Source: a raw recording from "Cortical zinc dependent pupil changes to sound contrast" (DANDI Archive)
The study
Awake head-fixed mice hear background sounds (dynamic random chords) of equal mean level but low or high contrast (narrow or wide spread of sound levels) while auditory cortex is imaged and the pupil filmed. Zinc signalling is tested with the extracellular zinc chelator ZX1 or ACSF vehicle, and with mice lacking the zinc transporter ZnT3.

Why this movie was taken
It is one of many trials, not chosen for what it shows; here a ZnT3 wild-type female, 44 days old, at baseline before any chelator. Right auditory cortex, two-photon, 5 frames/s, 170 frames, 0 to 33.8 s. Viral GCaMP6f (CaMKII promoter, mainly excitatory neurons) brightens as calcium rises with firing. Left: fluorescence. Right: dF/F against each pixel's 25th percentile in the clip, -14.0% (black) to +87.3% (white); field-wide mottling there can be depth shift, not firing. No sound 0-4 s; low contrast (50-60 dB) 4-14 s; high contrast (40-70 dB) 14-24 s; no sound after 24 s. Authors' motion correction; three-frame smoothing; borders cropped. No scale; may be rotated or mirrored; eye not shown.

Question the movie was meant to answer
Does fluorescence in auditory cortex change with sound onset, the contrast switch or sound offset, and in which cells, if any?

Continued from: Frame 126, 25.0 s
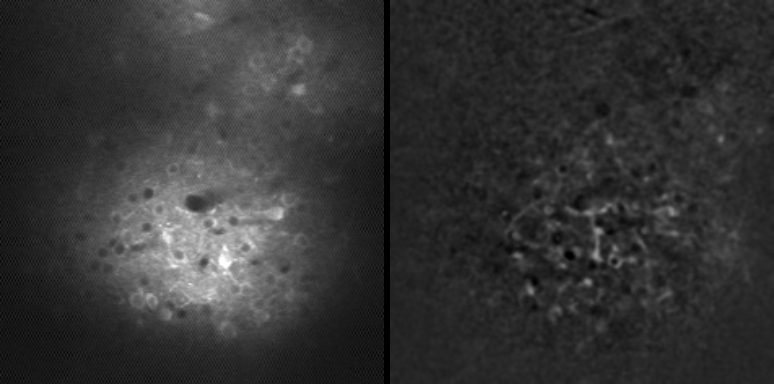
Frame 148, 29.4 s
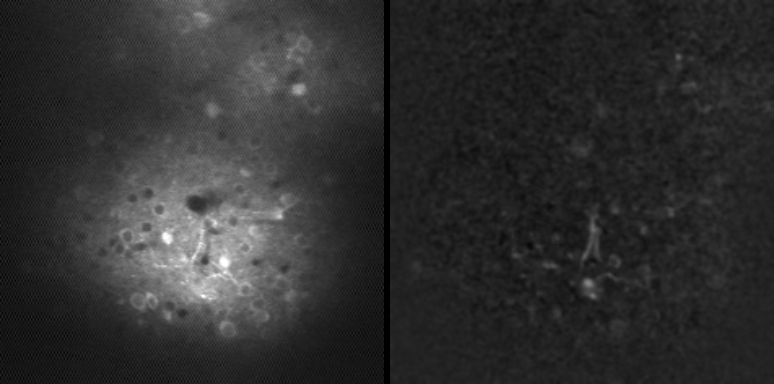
More than four seconds after sound offset, excitatory processes in the patch produce one of the clearest calcium transients in the trial. From about 28.2 s, and steeply from 28.4 s, a thick process below the vessel, long branches to either side and a compact pair of spots near the lower edge brighten together, peak at 28.8 s, then mostly fade by 29.4 s. The vessel and brightly filled cells barely change, so calcium entry from a spike burst is more likely than movement. These are probably dendrites of one neuron whose soma may lie outside the plane, though several neurons could be active together. The spots fade least, perhaps because thicker compartments clear calcium more slowly.

Earlier, the tissue settles by 25.8 s, when the process along the vessel's margin has gone, supporting displacement. Smaller events follow one by one: the soma with the tapering dendrite rises weakly near 26.2 s, a compact spot in the upper cluster climbs to about 40% by 26.6 s and holds near 35% until 28.0 s, and a forked process in the patch appears at 27.2 s and is gone by 28.0 s, following a different path and so perhaps belonging to another cell. The long delays favour spontaneous firing over an offset response.

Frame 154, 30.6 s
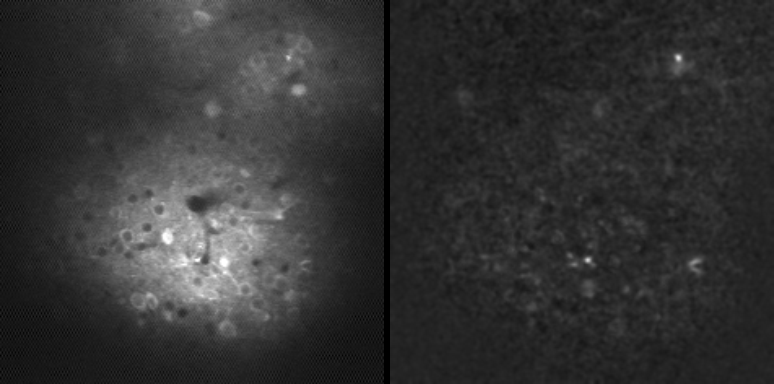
The dendritic burst finishes clearing, and about six seconds into silence a few separate structures become active. The process below the vessel dims steadily and is almost gone from dF/F by 30.0 s, while the paired spots near the lower edge fade more slowly, as expected if thicker compartments clear calcium later. The vessel's branch darkens as the process beside it disappears, so focal loss may speed the end.

In the upper cluster, the compact spot that was active before the dendritic burst and had faded by 29.0 s fires again. It climbs from 29.8 s, nears the dF/F ceiling by 30.2 to 30.4 s and stays bright at 30.6 s, with a softer glow beside it. Neighbouring cells keep their outlines, which favours spontaneous calcium entry, probably into a dendrite or a small part of a soma.

A V-shaped process at the patch's margin and puncta at the vessel branch's tip strengthen by 30.4 s. Both arise as the patch mottles, so they are weaker candidates; displacement at the vessel's edge could explain the puncta.

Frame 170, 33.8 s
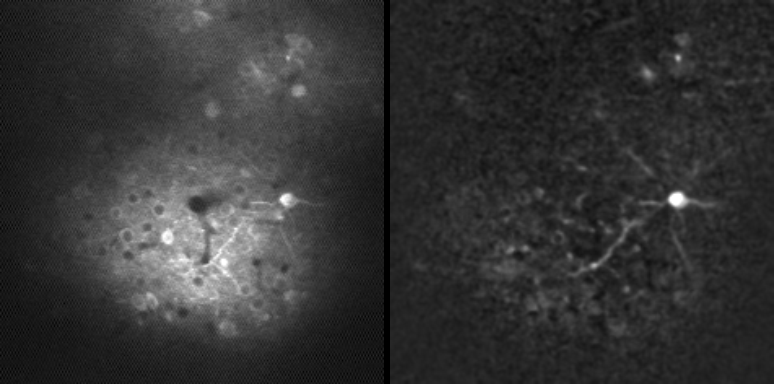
Nearly ten seconds after sound offset, a single neuron at the patch's edge fires strongly enough to light its soma and several radiating dendrites. They are inconspicuous at 33.2 s and bright together at 33.8 s, with the longest dendrite crossing the patch toward the tip of the vessel's branch. Action potentials spreading back into the dendrites and opening their calcium channels would fit this. The vessel and filled cells keep their shapes, so focus alone is unlikely. The clip ends before any decay, so burst length is unknown. The compact spot in the upper cluster brightens again in the same half second.

Earlier, a spiky cell in the upper cluster, probably the one active before sound, climbs from about 31.0 s to a peak near 32.2 s, then fades gradually. The separate soma on the far side of the field, also active before sound, peaks around 31.2 to 31.4 s. A branched process in the patch at 33.2 s is weaker evidence, because the patch mottles then.

These staggered events suggest spontaneous firing. Across this trial, the only clear shared change near a sound transition is the neuropil rise at the switch to high contrast; onset brings at most a weak, brief one, and movement hides the time around offset.

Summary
Excitatory neurons of auditory cortex receive thalamic and local input. When they fire, calcium enters through voltage-gated channels and GCaMP6f brightens, then dims as calcium is cleared. Here activity combined sparse events in single cells with shared rises in neuropil, the pooled signal of dendrites and axons. In the first silence, the patch brightened by about 5% dF/F from 0.0 to 0.6 s, a wedge-shaped body fired with it, and a spiky cell and three other somata rose together from about 1.6 s. These faded by about 8 s. Late in low contrast the neuropil rose briefly at 12.0 to 12.4 s. Around the switch it rose by about 5% again (13.4 to 14.2 s) and stayed up until 16.4 s, with a beaded process at 14.0 to 14.2 s and a neuron above the patch at 15.6 to 16.6 s. Tissue displacement between about 16.6 and 21.2 s, largest from 17.8 s as the pupil began to dilate, and again near sound offset, hid much of the rest; a thin process still fired at 22.6 to 23.2 s. In the final silence, dendrites fired at 28.4 to 28.8 s, upper-cluster structures at 26.4 to 32.2 s, and a neuron with its dendrites by 33.8 s, probably all spontaneously.

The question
The movie answers this partly. At the contrast switch, neuropil across the patch brightened by about 5% dF/F and held for two seconds, with a beaded process and a soma with a tapering dendrite rising at 14.0 to 14.2 s. This is the best candidate response, but about a third of the neuropil rise came by 13.8 s, and an equal rise came near 12 s with no switch. Of two other low-to-high trials from different mice, one shows a smaller rise there and one no clear step. Sound onset brought only a weak, brief rise of about 2% in neuropil and in the soma with the tapering dendrite, already begun at 3.8 s and mixed with movement. Offset brought no clear response, but displacement could hide one. The clearest late single-cell events came in silence (28.8, 33.8 s). Repeated trials aligned to each transition are needed.

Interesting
1. At 28.4 to 28.8 s several dendrites brighten without a visible active soma, whereas at 33.8 s a soma and its dendrites are bright together. Both could be back-propagating spikes, or the first could be a local dendritic event. I am fairly sure of the calcium rises, unsure of their origin. Faster multi-plane imaging of sparsely labelled cells, with somatic recording, would test this.

2. Neuropil rises of similar size follow the start of recording, come near 12 s in steady sound, and accompany the switch, while few somata join the last two. Shared input too weak to fire most somata in view could explain this; in mouse visual cortex neuropil responds more reliably than single somata (PMC5519560). I am fairly sure of the 12 s rise, because cell outlines hold, less sure that the switch caused the third. Many trials, sham switches and a calcium-insensitive marker to track depth would test it.

3. The pupil widens from 103% (16 to 18 s) to 173% (24 to 26 s) of its pre-sound mean, and the largest displacement falls at the start of that dilation. The mouse probably moved and became aroused, perhaps by the sound, perhaps on its own; in mice, twitches precede pupil dilation (PMC13326863). The timing is clear, the cause is not. Filming the body and comparing trials with and without a switch would help.

